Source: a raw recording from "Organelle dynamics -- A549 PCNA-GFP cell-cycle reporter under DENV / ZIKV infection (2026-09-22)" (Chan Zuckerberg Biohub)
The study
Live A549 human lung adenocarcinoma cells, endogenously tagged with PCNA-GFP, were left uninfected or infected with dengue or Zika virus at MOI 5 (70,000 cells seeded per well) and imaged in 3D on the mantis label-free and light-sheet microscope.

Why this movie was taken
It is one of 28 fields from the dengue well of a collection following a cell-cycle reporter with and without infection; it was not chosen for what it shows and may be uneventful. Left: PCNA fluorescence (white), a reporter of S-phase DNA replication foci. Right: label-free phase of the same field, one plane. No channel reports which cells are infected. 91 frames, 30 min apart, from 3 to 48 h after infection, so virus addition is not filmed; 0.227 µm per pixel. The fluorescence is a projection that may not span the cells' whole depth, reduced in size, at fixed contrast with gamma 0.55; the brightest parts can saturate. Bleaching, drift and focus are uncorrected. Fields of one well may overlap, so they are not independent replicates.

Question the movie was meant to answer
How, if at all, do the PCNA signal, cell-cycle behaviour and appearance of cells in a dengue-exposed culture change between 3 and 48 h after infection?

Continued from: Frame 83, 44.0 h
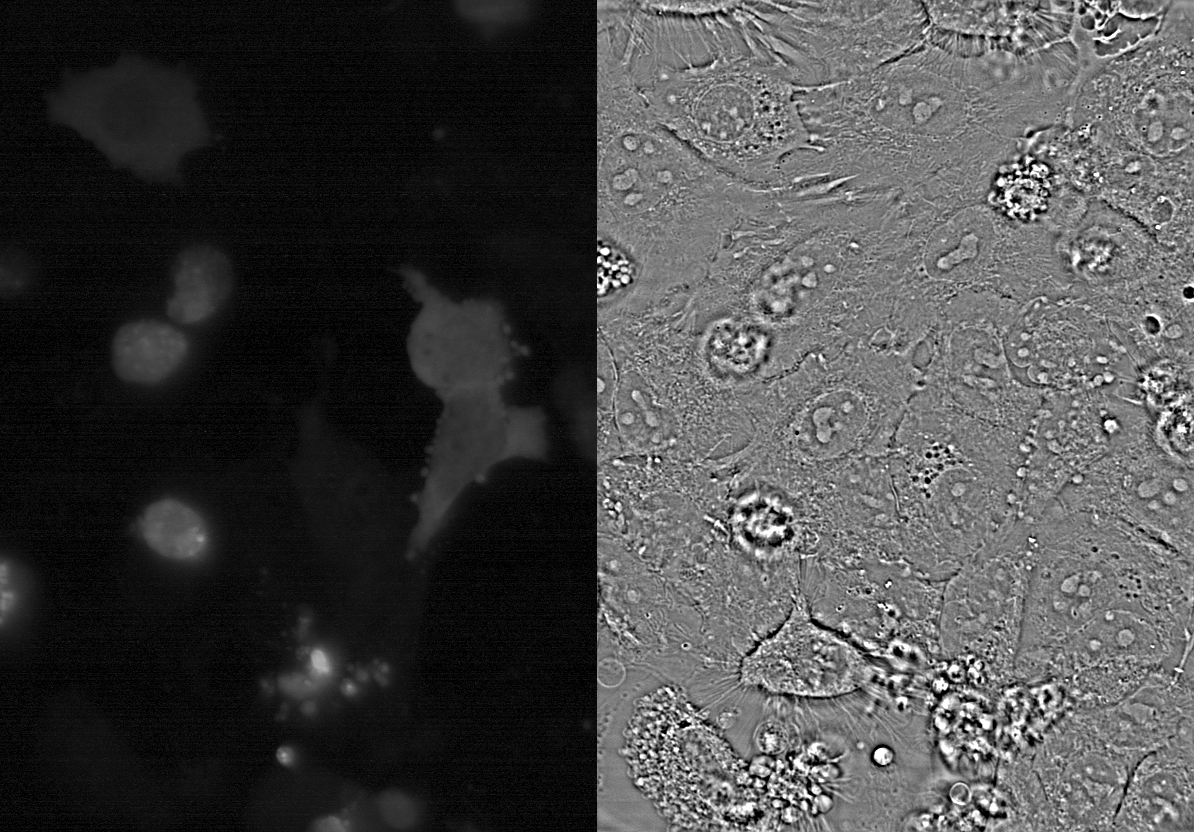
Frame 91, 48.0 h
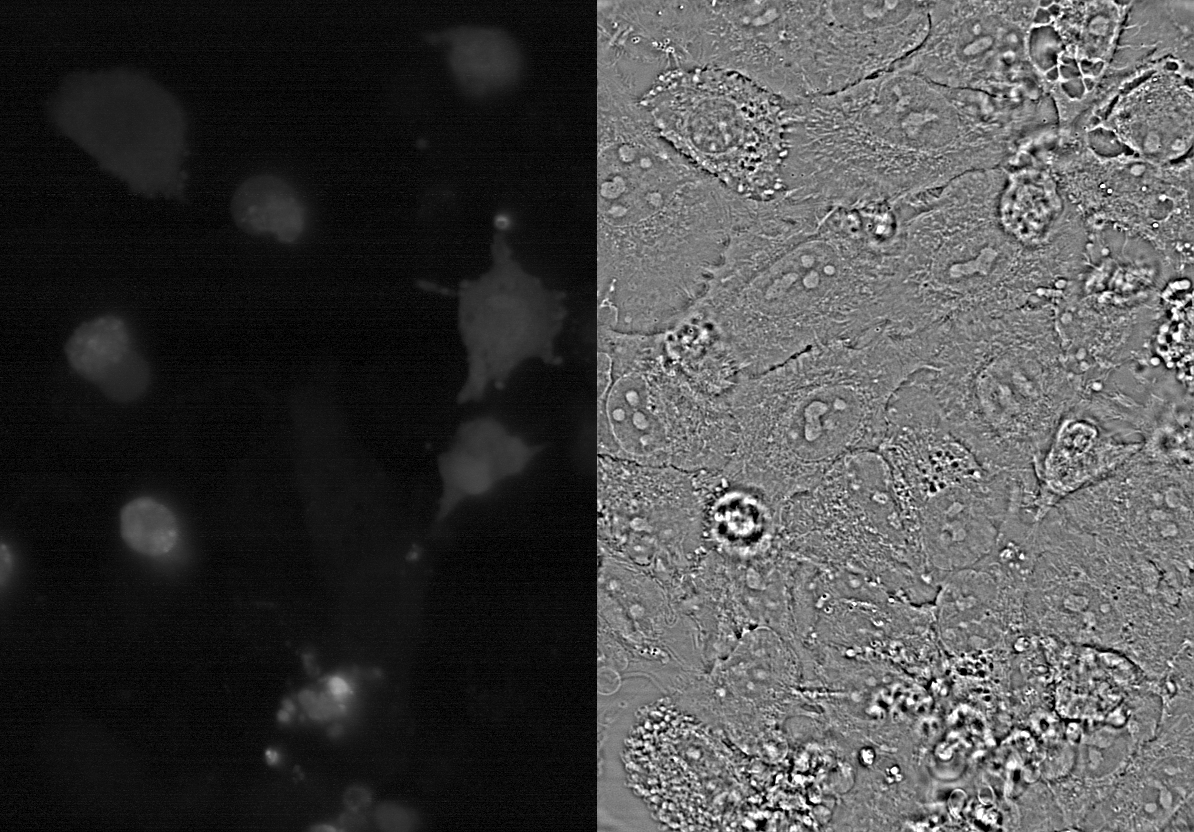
The delayed central cell's daughters separate but still have not restored a normal G1 PCNA pattern about 9 h after furrowing. They stay joined side by side through 47.0 h. The lower daughter's nucleus, visible in phase, is dimmer in PCNA than part of its cytoplasm at 45.0–46.5 h; a small, rounded brighter region appears at 47.0 h and the cell retracts by 47.5 h. Late import, an overlying body, greater thickness or early death could explain it. The upper daughter is spiky and spread by 48.0 h with PCNA almost even. This persistence makes a merely slow re-import less likely than a lasting defect; exit from the cycle is another option, because nuclear PCNA falls in cells becoming quiescent [PMC5464964].

The left-hand dead cells never recover: one extrudes a smooth, PCNA-containing bleb from 44.5 h that enlarges, suggesting failing volume control after apoptosis. The lower PCNA-negative cell that was retracted at 44.0 h becomes two bodies by 44.5 h and flattens by 45.0 h, as in division. Large vacuoles crowd cells at the upper right.

Over 45 h, one cell was delayed in G2 and death accumulated, but replication ran to completion in several nuclei and division continued to the end. Uninfected fields kept replicating, PCNA-bright nuclei at 48 h, so the contrast points towards infection, but infection is unmarked and each condition here is one well.

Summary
PCNA loads onto replicating DNA in S phase, disperses after replication, spreads through the cell when the nuclear envelope opens, and normally returns to daughter nuclei. The large left cell showed this sequence: replication foci at 3.0 h, none by 8.0 h, probable prophase at 9.5 h, furrowing at 10.0 h and re-formed daughter nuclei by 10.5 h. The central cell was slower. Its foci appeared at 6.0 h and vanished by 24.0 h, its envelope opened by 37.0 h, and it furrowed by 38.5 h. Its daughters re-formed nuclei but had no clear nuclear PCNA enrichment through 46.5 h, and the upper daughter still had none at 48.0 h.

PCNA-positive cells collapsed, probably by apoptosis, around 12.0, 22.5, 24.0, 25.0 and 39.5 h. The 25.0 h one was a daughter of the left cell, whose foci lasted only from 15.5 to about 20 h and never reached a late-S pattern. PCNA-negative cells kept dividing until about 44.5 h. Large vacuoles preceded collapse in some of them but resolved in others. Much of the culture stayed spread and attached at 48.0 h.

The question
The movie answers the question partly. At 3.0–24.0 h, foci and even nuclear PCNA show active replication and other interphase states, and 10.0–10.5 h shows mitosis. After 24.0 h no nucleus in this field shows replication foci, cell deaths accumulate, vacuoles enlarge, and by 48.0 h the surviving PCNA signal is dim and diffuse. Three uninfected fields from another well still had replicating, PCNA-bright nuclei at 48.0 h, with fewer obvious deaths of PCNA-positive cells. Two other fields of the dengue well also lost most of their PCNA-positive cells, although one kept foci in one nucleus until about 37 h. Brightest PCNA levels fell by about half here and by at most a third in the uninfected fields, so bleaching alone does not explain the loss. The contrast suggests an effect of infection, but it compares one well with one well, and no marker shows which cells are infected.

S phase itself is long in uninfected cells (13.5–15.5 h in three nuclei), so the central cell's 18 h is only modestly slow. Its 13 h G2 stands out more, against 2–6.5 h. No uniform arrest occurs, since the delayed cell still divided at 38.5 h and others divided later.

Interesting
1. A 13 h G2 preceded daughters whose nuclei re-formed without normal PCNA accumulation. Replication damage carried through mitosis, faulty import or cell-cycle exit could link them. I am fairly sure of the sequence, but it is one cell and the link is a guess. Imaging γH2AX, a nuclear-import reporter and a lamin marker in infected and mock cells would test it.

2. Large vacuoles had different outcomes: some vacuolated PCNA-negative cells collapsed (37.5 and 43.0 h), while a neighbour lost its vacuoles by 42.5 h and survived, and the central cell divided while vacuolated. Swollen ER, endosomes or another osmotic change could produce them. I am confident they can reverse, but their origin is unknown. ER and endosome markers with viral NS3 or E staining would help. The small dark perinuclear vesicles also occur in uninfected cells and are a different matter.

3. The left cell's daughter lost its replication foci about 5 h into S phase and died about 5 h later. The abrupt loss, without late-S clusters, suggests that replication stopped early and that death followed. Bright PCNA cells replicate and divide under the same imaging in uninfected fields, which argues against light or the tag alone, but this is one cell. Tracking S-phase completion and death cell by cell, with an infection marker and replicate wells, would test it.

